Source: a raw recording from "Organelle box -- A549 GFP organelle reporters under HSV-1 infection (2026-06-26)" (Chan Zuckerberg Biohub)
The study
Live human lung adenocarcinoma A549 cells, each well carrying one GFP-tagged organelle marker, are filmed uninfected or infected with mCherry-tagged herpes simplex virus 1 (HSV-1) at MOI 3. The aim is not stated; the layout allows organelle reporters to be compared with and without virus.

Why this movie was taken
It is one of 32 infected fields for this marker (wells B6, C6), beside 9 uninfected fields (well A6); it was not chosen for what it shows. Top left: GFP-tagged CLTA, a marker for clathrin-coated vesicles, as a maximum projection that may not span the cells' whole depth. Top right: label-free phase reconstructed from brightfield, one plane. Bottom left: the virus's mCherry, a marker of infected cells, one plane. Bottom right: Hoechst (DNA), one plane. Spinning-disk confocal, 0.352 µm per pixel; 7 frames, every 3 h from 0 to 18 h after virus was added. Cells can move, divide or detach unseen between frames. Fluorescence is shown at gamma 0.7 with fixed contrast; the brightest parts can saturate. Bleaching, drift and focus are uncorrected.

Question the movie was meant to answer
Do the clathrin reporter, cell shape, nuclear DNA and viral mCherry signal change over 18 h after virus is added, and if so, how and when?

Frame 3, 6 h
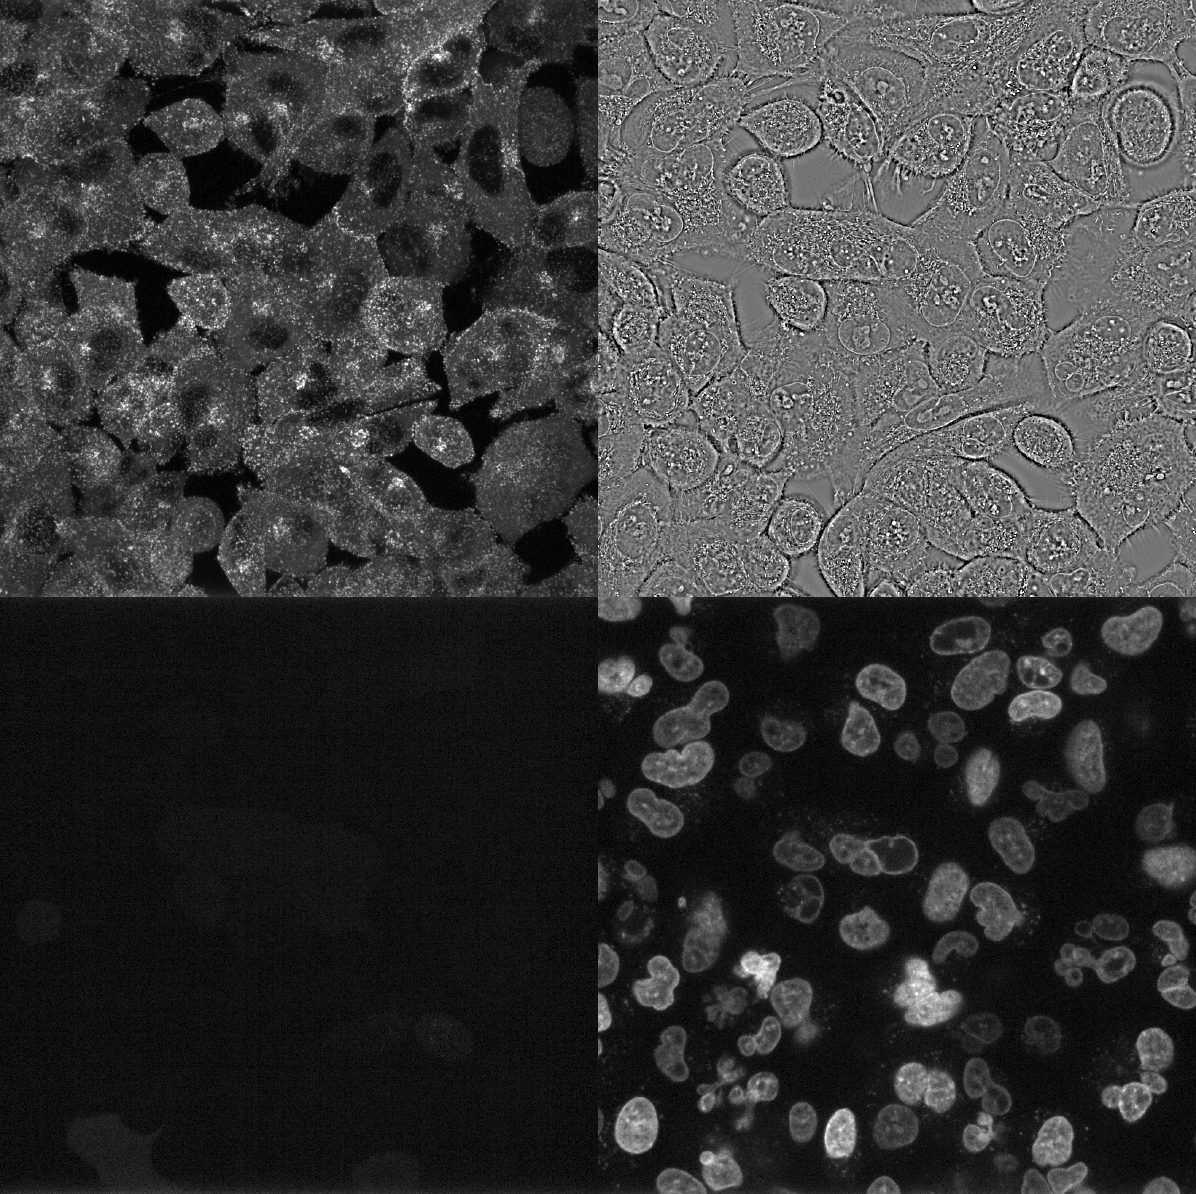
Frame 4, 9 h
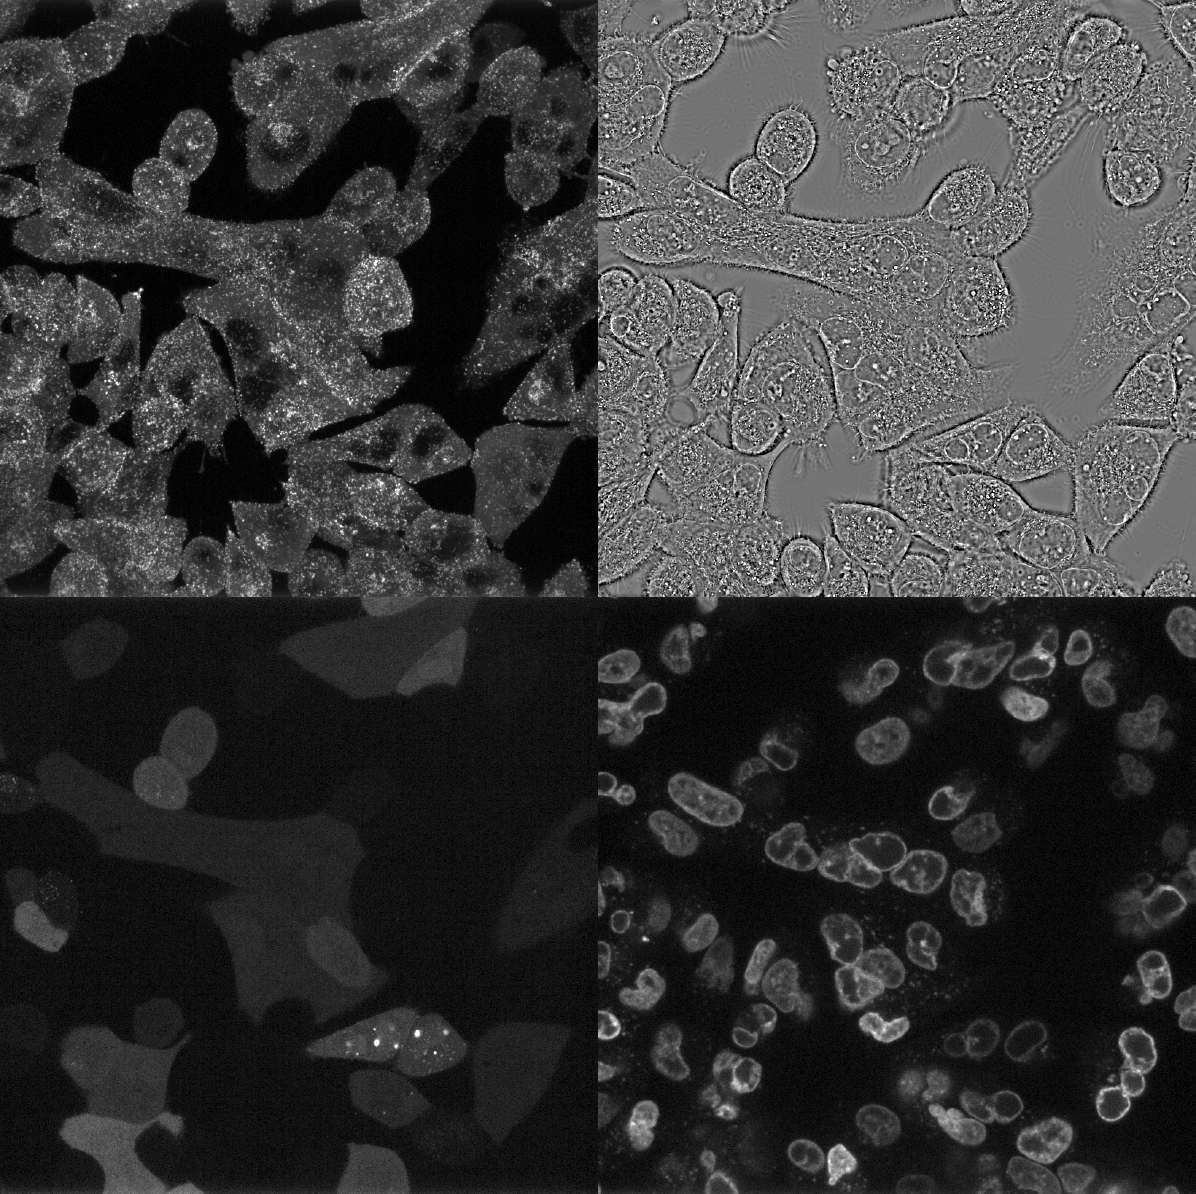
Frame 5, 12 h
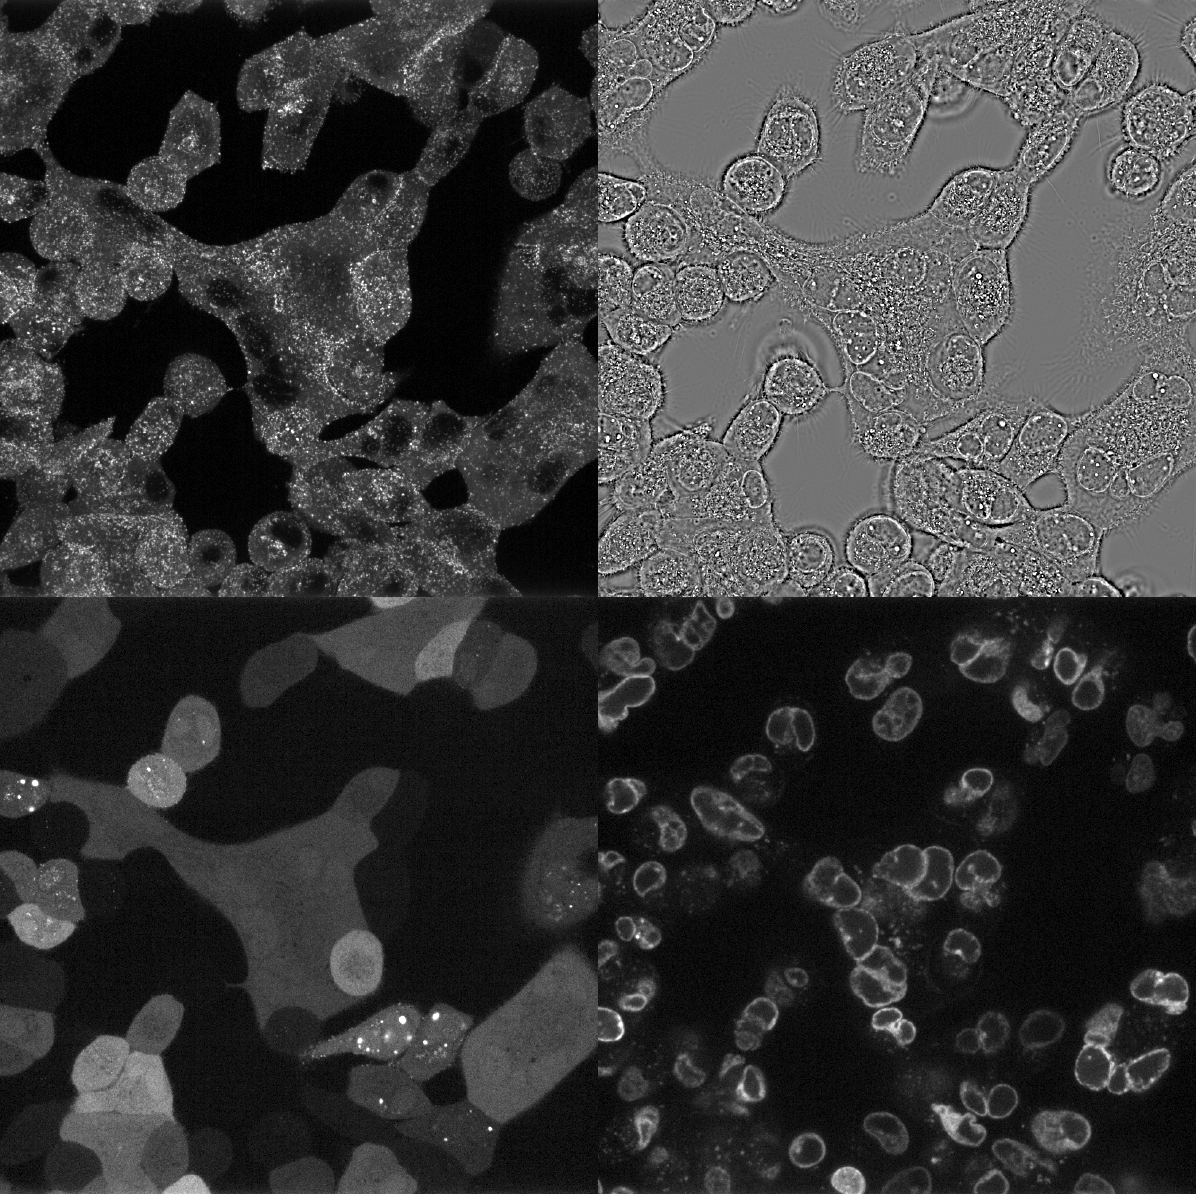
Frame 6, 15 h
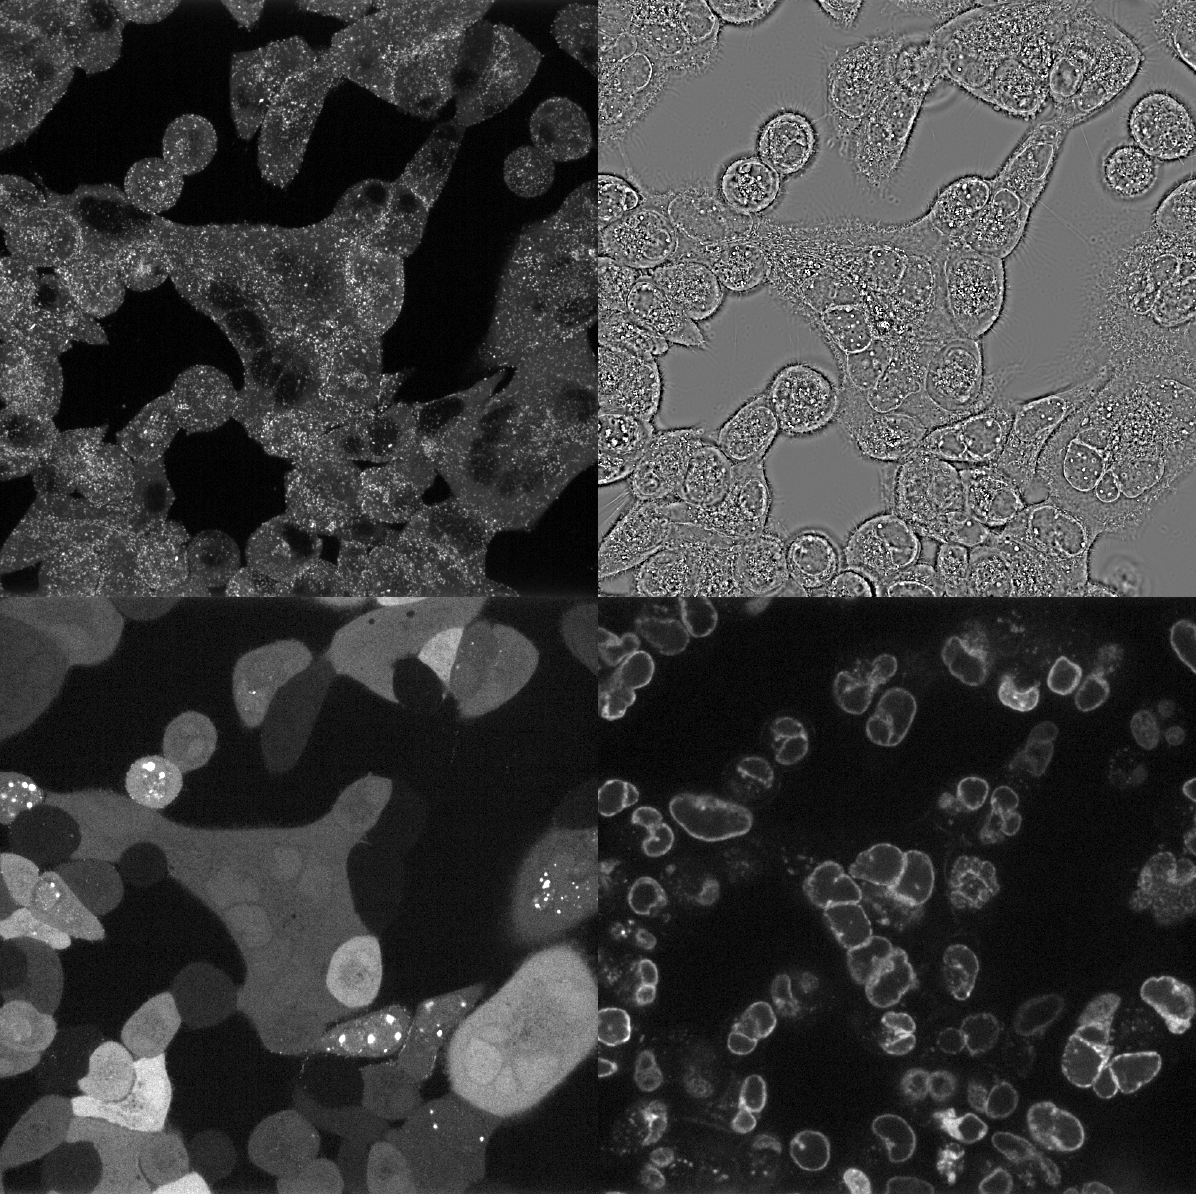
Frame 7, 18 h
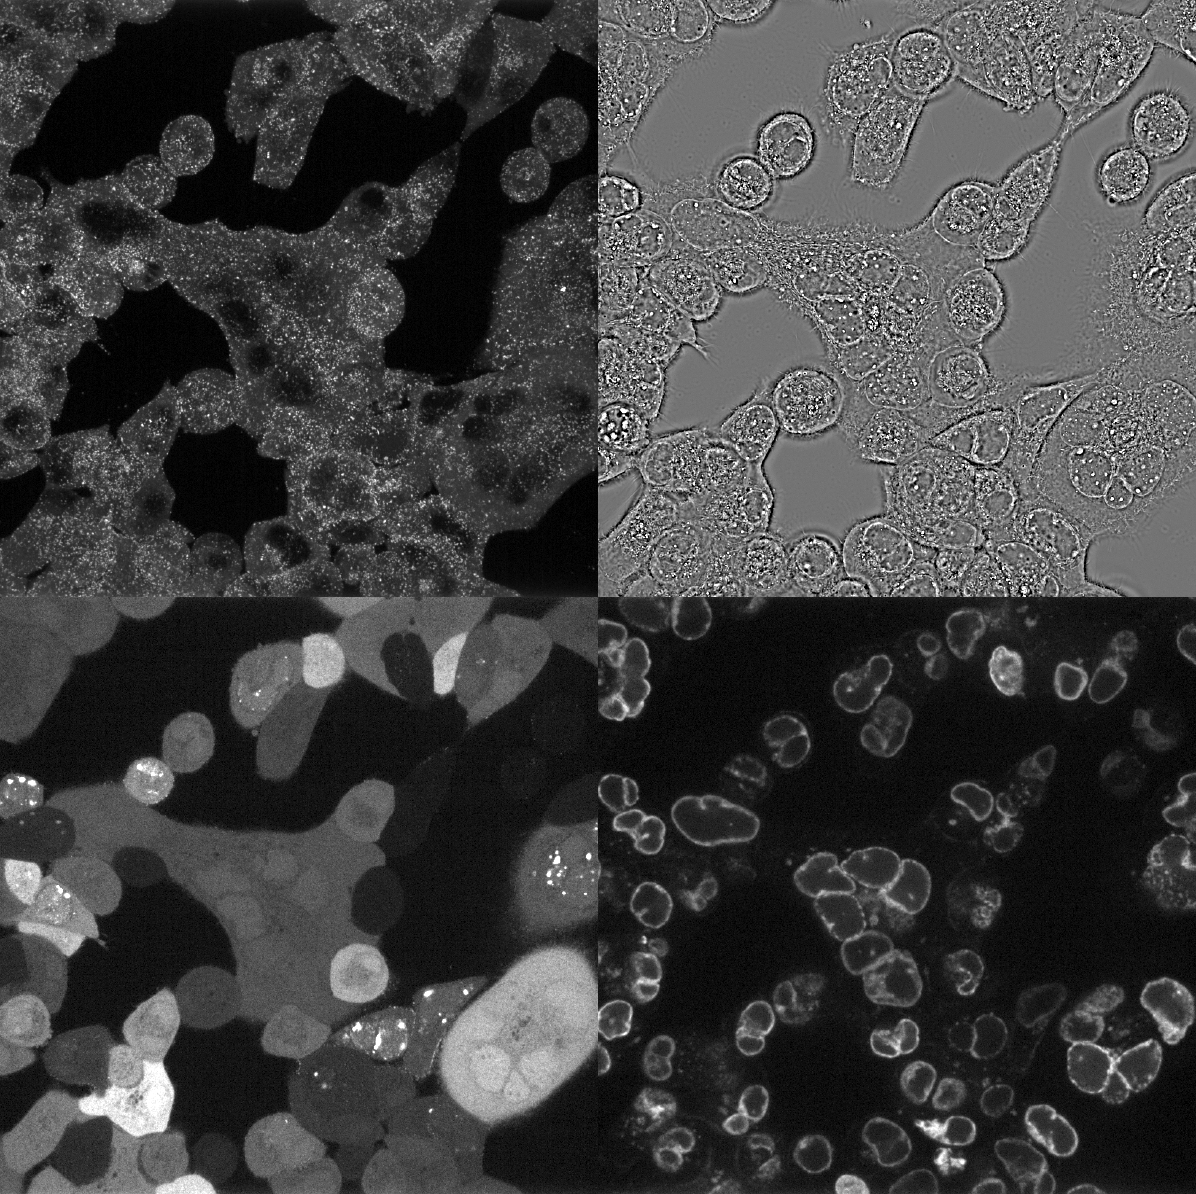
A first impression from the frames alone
MCherry splits into bright-spot and diffuse phenotypes that do not follow expression level. Seen: a few cells hold discrete, bright mCherry spots from 9 h, and the spots grow or multiply to 18 h. Much brighter cells, including the brightest multinucleate cell, stay diffuse. The early pair has weak Hoechst nuclei and only moderate diffuse signal. Concentration-driven aggregation should favour the brightest cells, so it does not explain this alone. Inference: spotted cells may be in a different infection state (stalled, abortive, host-restricted, or with mCherry captured in lysosomes or aggresomes), or may carry a variant virus expressing a different reporter form. The fusion partner is unknown.

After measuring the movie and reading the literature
Viral red label clumps in some infected nuclei
In four filmed fields of herpes-infected lung cells, the virus's red label formed strong spots in 44 of 190 red nuclei by 18 hours, while some equally bright or brighter cells showed none in the plane filmed; what the spots are made of was not tested.

HSV-1 builds capsids in the nucleus, and fluorescent tags on the small capsid protein VP26 are known to drive bright nuclear aggregates. The first reader saw mCherry spots in some cells while brighter ones stayed diffuse, and suggested stalled infection, lysosomal capture or a variant reporter. The decisive tests (reporter sequence, stains, z-stacks, plaque purification) cannot be run here, so cause is inferred.

Spots are real. Detections in the main movie rise from 1 at 6 h to 42 at 9 h and 127 at 18 h; they recur in 3 of 3 other infected fields opened and are absent in 2 of 2 uninfected. Hoechst and GFP are not raised there. At 18 h, 44 of 190 mCherry-positive nuclei hold strong spots and 71 hold strong or weak ones, so the split is graded.

Two parts of the reading change. Strong spots are mainly nuclear (about 33/36 at 9 h, 64/77 at 12 h, 192/260 at 18 h), against lysosomes or aggresomes for these; faint detections in the main movie are near chance. Hollowing and Hoechst do not differ over four fields at 18 h, so stalled infection is unsupported. And spots are not independent of expression: 16/38 in the brightest fifth of nuclei v 4/40 in the dimmest, though this vanishes in the main movie with cytoplasmic mCherry.

The best explanation is nuclear aggregation of viral structural protein carrying mCherry, plausibly VP26. Nagel et al. (PMC3432071) describe such aggregates in a fraction of nuclei. Overlays put several spots on phase-dense bodies and counts exceed chance modestly (51 v 36% at 18 h), but pixel correlation is about zero. The record names no fusion partner and says mCherry fills cells.

Why only some cells is open. Spotted nuclei stay so in 28/30 steps; 0/43 brighter diffuse nuclei became strongly spotted against 7/171 dimmer ones, not a significant difference, and a looser link gives 1/54. Diffuse nuclei contain unlabelled phase-dense bodies (3.19 v 3.94 per 1000 px at 18 h, fewer at 12 h, 2.50 v 4.04), 'unlabelled' being partly by construction; these bodies are not proven viral. Mixed reporter forms, or one reporter governed by stage or capsid-partner balance, both fit.

mCherry is a single plane: projection cannot create the spots, but the plane can miss them, so diffuse nuclei are over-counted. Saturation, 3-h gaps, multinucleate cells and two infected wells limit the rest. New here is only same-cell persistence in A549.

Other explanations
1. Debris, noise or bleed-through: rejected (0-4 detections per uninfected frame; no Hoechst or GFP rise). ~2%.
2. Lysosome or cytoplasmic aggresome capture: against it for strong spots at 9-12 h (about 97/113 nuclear); not excluded for faint or late cytoplasmic ones; no marker stain. ~10% as the main cause.
3. Stalled or abortive infection: not supported; hollowing equal, mCherry median higher not lower (309 v 198 at 18 h). Viral gene stage not stained, so not excluded. ~10%.
4. Concentration-driven aggregation by total mCherry: the first reader's own refuter is partly met (16/38 v 4/40) but weak or absent with cytoplasmic mCherry. Sole cause ~10%; contributor likely.
5. Single-plane sampling: spots above or below the plane are missed, so the number of 'diffuse' nuclei is an upper bound. Unlikely to explain the giant cell, whose several in-focus hollow nuclei hold phase-dense bodies, but no z-stack tests it.
6. Variant virus: allowed, untested.

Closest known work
NEAREST, PMC3432071 (opened; Nagel 2012, HSV-1 with tagged VP26): same - intranuclear bright aggregates in a fraction of infected nuclei, depending on tag, cell type and time; 25% of nuclei at 6 h and 70% by 10 h with GFP-VP26, and first aggregates in a few cells by 12 h in untagged virus by antibody; amorphous electron-dense material with VP5, VP26, pUL25, pUL17. Captions of Figs 3-5 suggest a close match; figures not seen. Different - known tags, Vero/RPE/HeLa, fixed cells. Left as new here: only the same-cell follow-up in A549 (28/30 persistence, bright cells staying diffuse), with an unnamed reporter.
PMC4664988 (opened; review): mCherry and other VP26 fusions in pseudorabies virus form nuclear 'assemblons'; expression and dimerisation affect them; mixed plaque phenotypes are attributed to adaptive changes.
PMC3116869 (opened): mRFP-VP26 gives nuclear puncta and a separate soluble reporter fills cells, two viruses by design.
PMC7948757 (opened): staged single-cell HSV-1 with tagged VP26/gM; no diffuse/spotted split in the passages read.
PMC2913958, PMC6570482, PMC10374626: openings only.

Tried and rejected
Rim bias of spots in nuclei: none. Dots shed over dim areas near spotted rather than bright diffuse cells: inconsistent between frames, including the reverse in the main movie at 18 h (0.12 v 0.50), n 3-29; not used. Pixel correlation of phase and mCherry: about zero. Abortive link through hollowing: no difference. Nuclear:perinuclear mCherry is higher in spotted nuclei (1.25 v 1.15 at 18 h) but is inflated by spot blur. The raw detector fires at corners of bright cells (overlay), so whole-frame counts are upper bounds. Phase-body density is lower in uninfected nuclei (0.4-0.8 per 1000 px v 1.8-2.0 at 6 h, 3-4.5 at 18 h in infected mCherry-positive nuclei), but phase contrast also differs between wells, and bodies are raised by 6 h, before mCherry; not proven viral.
Processing: mCherry is one plane, not a projection, so spots cannot be stacked from other depths; a single plane can hide spots. Gamma was inverted; saturation clips strong spots, compressing their contrast in bright cells; reduced image size could merge or erase faint dots.

